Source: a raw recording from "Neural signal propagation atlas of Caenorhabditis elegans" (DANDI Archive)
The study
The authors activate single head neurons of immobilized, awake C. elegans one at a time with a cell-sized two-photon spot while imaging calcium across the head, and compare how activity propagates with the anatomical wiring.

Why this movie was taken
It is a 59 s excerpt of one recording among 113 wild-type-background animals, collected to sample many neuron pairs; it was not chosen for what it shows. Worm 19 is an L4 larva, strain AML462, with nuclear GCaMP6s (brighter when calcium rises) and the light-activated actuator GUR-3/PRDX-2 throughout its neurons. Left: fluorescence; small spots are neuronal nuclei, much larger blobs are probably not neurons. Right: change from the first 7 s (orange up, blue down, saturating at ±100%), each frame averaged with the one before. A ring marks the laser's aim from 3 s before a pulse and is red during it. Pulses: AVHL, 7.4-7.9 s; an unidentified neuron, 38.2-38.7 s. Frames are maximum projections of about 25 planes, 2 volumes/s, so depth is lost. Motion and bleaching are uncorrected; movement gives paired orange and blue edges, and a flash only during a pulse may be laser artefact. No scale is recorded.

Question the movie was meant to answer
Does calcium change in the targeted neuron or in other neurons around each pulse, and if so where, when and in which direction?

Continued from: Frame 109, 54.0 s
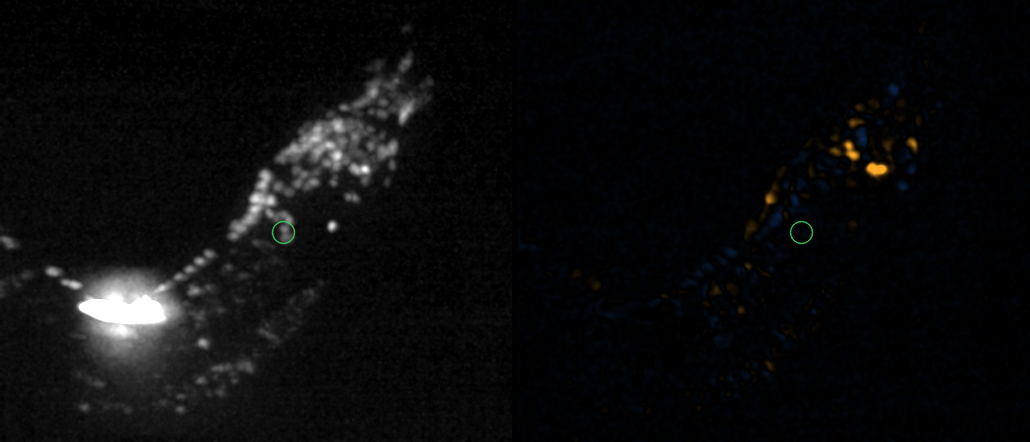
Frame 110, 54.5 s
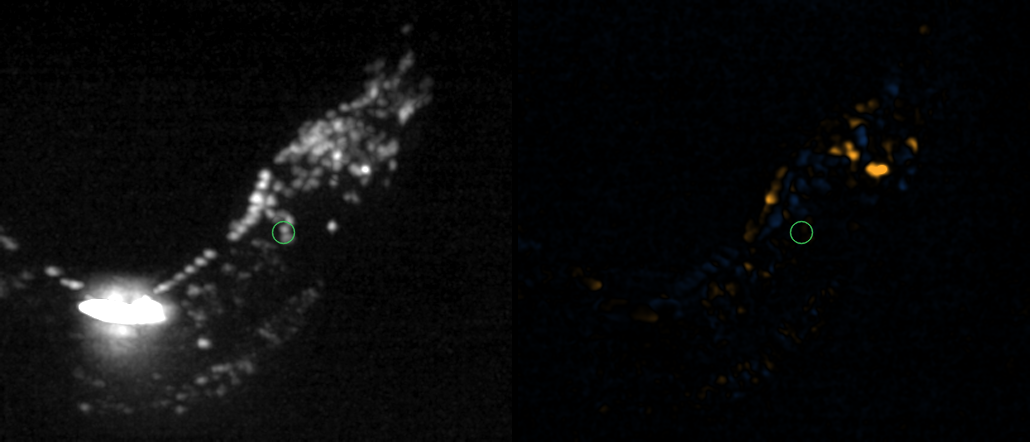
The active head neurons show no new calcium event here; the latest half-second is one more of the swings already attributed to movement. The isolated nucleus near the second target dims again while the bright ganglion nucleus recovers, and nuclei at the front of the probable ventral cord brighten slightly together. This recurring, opposite pattern again fits a small depth shift better than separate cells gaining and losing calcium within half a second.

Inside the second target, the nuclei also look slightly brighter, with a trace of GCaMP6s increase at one edge. Because nearby cord nuclei brighten at the same moment, and about 16 s have passed since the pulse, this is probably better sampling rather than a delayed response.

At the AVHL site, the compact nucleus stays bright and its ganglia-side neighbour weakens a little but remains well above baseline. Persistent elevation through these swings supports real, lasting calcium in both cells, without showing that AVHL's pulse caused it.

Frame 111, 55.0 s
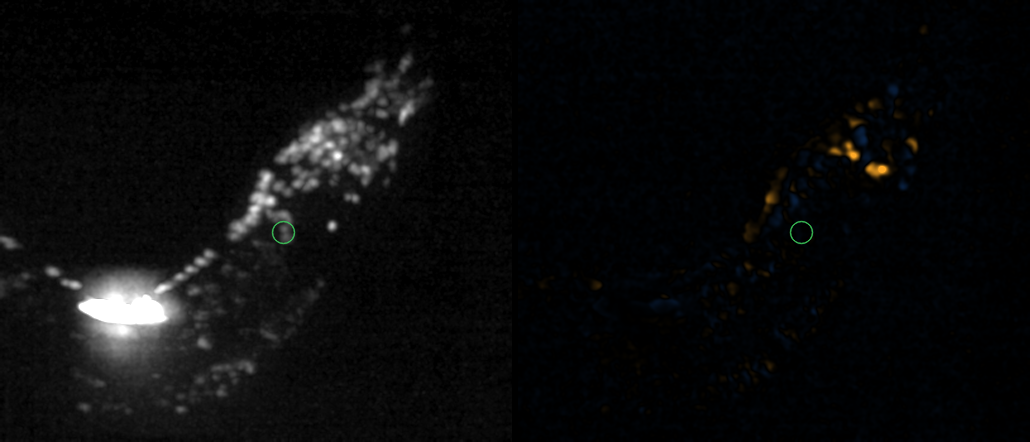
The head probably shifted in depth again, dimming many nuclei at once rather than ending their activity. At the AVHL site, the compact nucleus loses much of its brightness within half a second, and its ganglia-side neighbour also weakens. Calcium could be starting to fall there, but an isolated nucleus far behind the head dims just as abruptly, along with faint nuclei around it. At the front of the probable ventral cord, brightness moves from one nucleus to its neighbour. A shared drop in sampling explains this better than separate cells clearing calcium together. The change map still averages in the brighter previous volume, so it understates the loss at the AVHL site.

The nuclei inside the second target dim back too, which supports reading their 54.5 s brightening as better sampling; that neuron still shows no response almost 17 s after its pulse. The active ganglion nuclei and the one just anterior to the AVHL site stay elevated.

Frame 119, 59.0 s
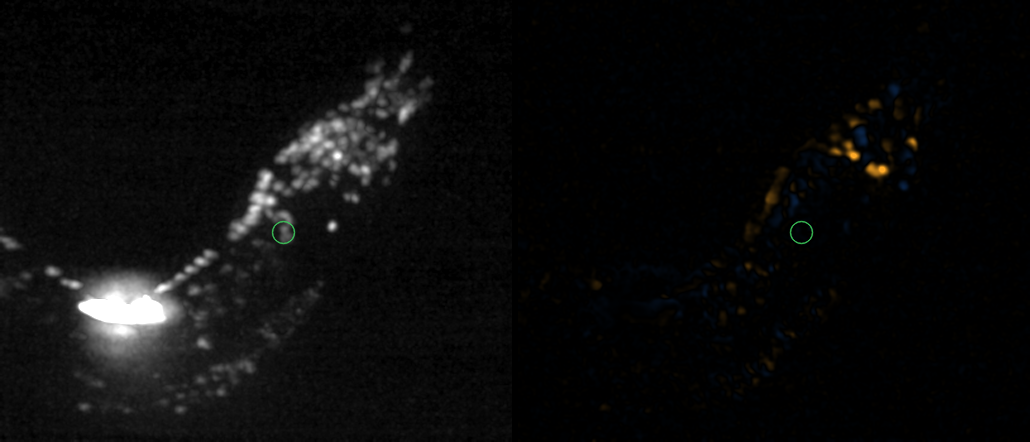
The head neurons end the movie much as they were: a small group holds raised calcium while slight movement keeps changing how well each nucleus is sampled. The compact nucleus at the AVHL site regains its brightness by 56.5 s, dips at 58.0 s, recovers, then dims again at 59.0 s. The isolated nucleus far behind the head dips and recovers with it at the same moments. This repeated, shared swing supports reading the 55.0 s loss as a depth shift rather than calcium clearance.

Beneath these swings, the compact nucleus and its ganglia-side neighbour, the active ganglion pair, the nucleus just anterior to the site and one at the front of the probable ventral cord keep clear GCaMP6s increases. The source nearest AVHL's aim point does not: it stays at rest. Persistence in the others fits graded plateaus or continuing network input, though neither mechanism is shown here. Two nuclei in the ganglia have dimmed by about a third since the start. Most nuclei have not, so general bleaching is unlikely; falling calcium, inhibition or local drift remain possible.

The second targeted neuron shows no detectable response about 20 s after its pulse. The AVHL site's rise began three to four seconds after its own pulse, a delay also seen at targets in other worms of this dataset, so a response is likely there. A single trial still cannot separate spread to other cells from spontaneous activity.

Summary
In this worm's head, neurons exchange graded signals through synapses, gap junctions and neuropeptides (known from other work), and nuclear GCaMP6s reports the resulting calcium slowly. Calcium was near baseline at 0.0 s. AVHL's pulse (7.4-7.9 s) gave only a flash, mostly gone in the next volume and probably artefact. From about 11 s two overlapping nuclei at the AVHL site rose strongly. The source nearer the aim point about tripled, peaked at 15-16 s and was back at rest by about 45 s; a compact nucleus at the edge reached at least three times rest and stayed raised to 59.0 s. Other head neurons joined at different times: one near the probable nose (from about 11 s, mostly faded by 45.5 s), one just anterior to the site and ganglion nuclei (from about 20 s), the compact nucleus's neighbour (gradually from about 19 s, clear by 27 s), and one at the front of the probable ventral cord (from about 25 s, up by roughly a third). The lasting rises fit graded plateaus or persistent network input, but neither was shown. The second target stayed near baseline after 38.7 s. Half-second swings throughout the movie were probably movement in depth.

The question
The movie answers partly. Calcium rose at the AVHL site from about 11 s, three to four seconds after the pulse. Several targets in other worms of this dataset rose after similar delays, so a response is likelier than coincidence, but overlapping nuclei leave unclear which cell is AVHL. Increases followed just anterior to the site and in the ganglia some 12 s or more after the pulse, so spontaneous activity is as likely as spread. A few nuclei dimmed slowly, starting long before the second pulse and reaching about a third by the end in the ganglia. The second target showed no detectable response through 59.0 s, and no new neuron clearly joined after its pulse. One trial per target cannot establish cause.

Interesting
First, two adjacent cells at the AVHL site rise together and then part: one recovers over about 30 s, while the other stays active for over 45 s. The sustained one could be held by a calcium-channel plateau, continuing GUR-3/PRDX-2 signalling or network drive. The difference is probably real; its cause, and which cell is AVHL, are unknown. AVJ, whose cell body lies almost exactly where AVH's does (PMC8479555), is one candidate partner. Separate planes with NeuroPAL identities, then repeated and sham pulses with and without the actuator and in *unc-13* or *unc-31* mutants, would separate these.

Second, the compact nucleus's ganglia-side neighbour rises gradually, starting some 8 s later, and both then stay high. They could be coupled or share input. I am moderately sure of two cells, but not of a link. Stimulating each cell in gap-junction mutants would test it.

Third, two nuclei beside the active ganglion pair dim slowly from about 10 s. It could mean inhibition of tonically active neurons or calcium settling. General bleaching is unlikely because most nuclei kept their brightness, but local drift could contribute, so my confidence is low. A calcium-insensitive red nuclear marker would correct for movement, and GABA or glutamate-gated chloride channel mutants would test inhibition.

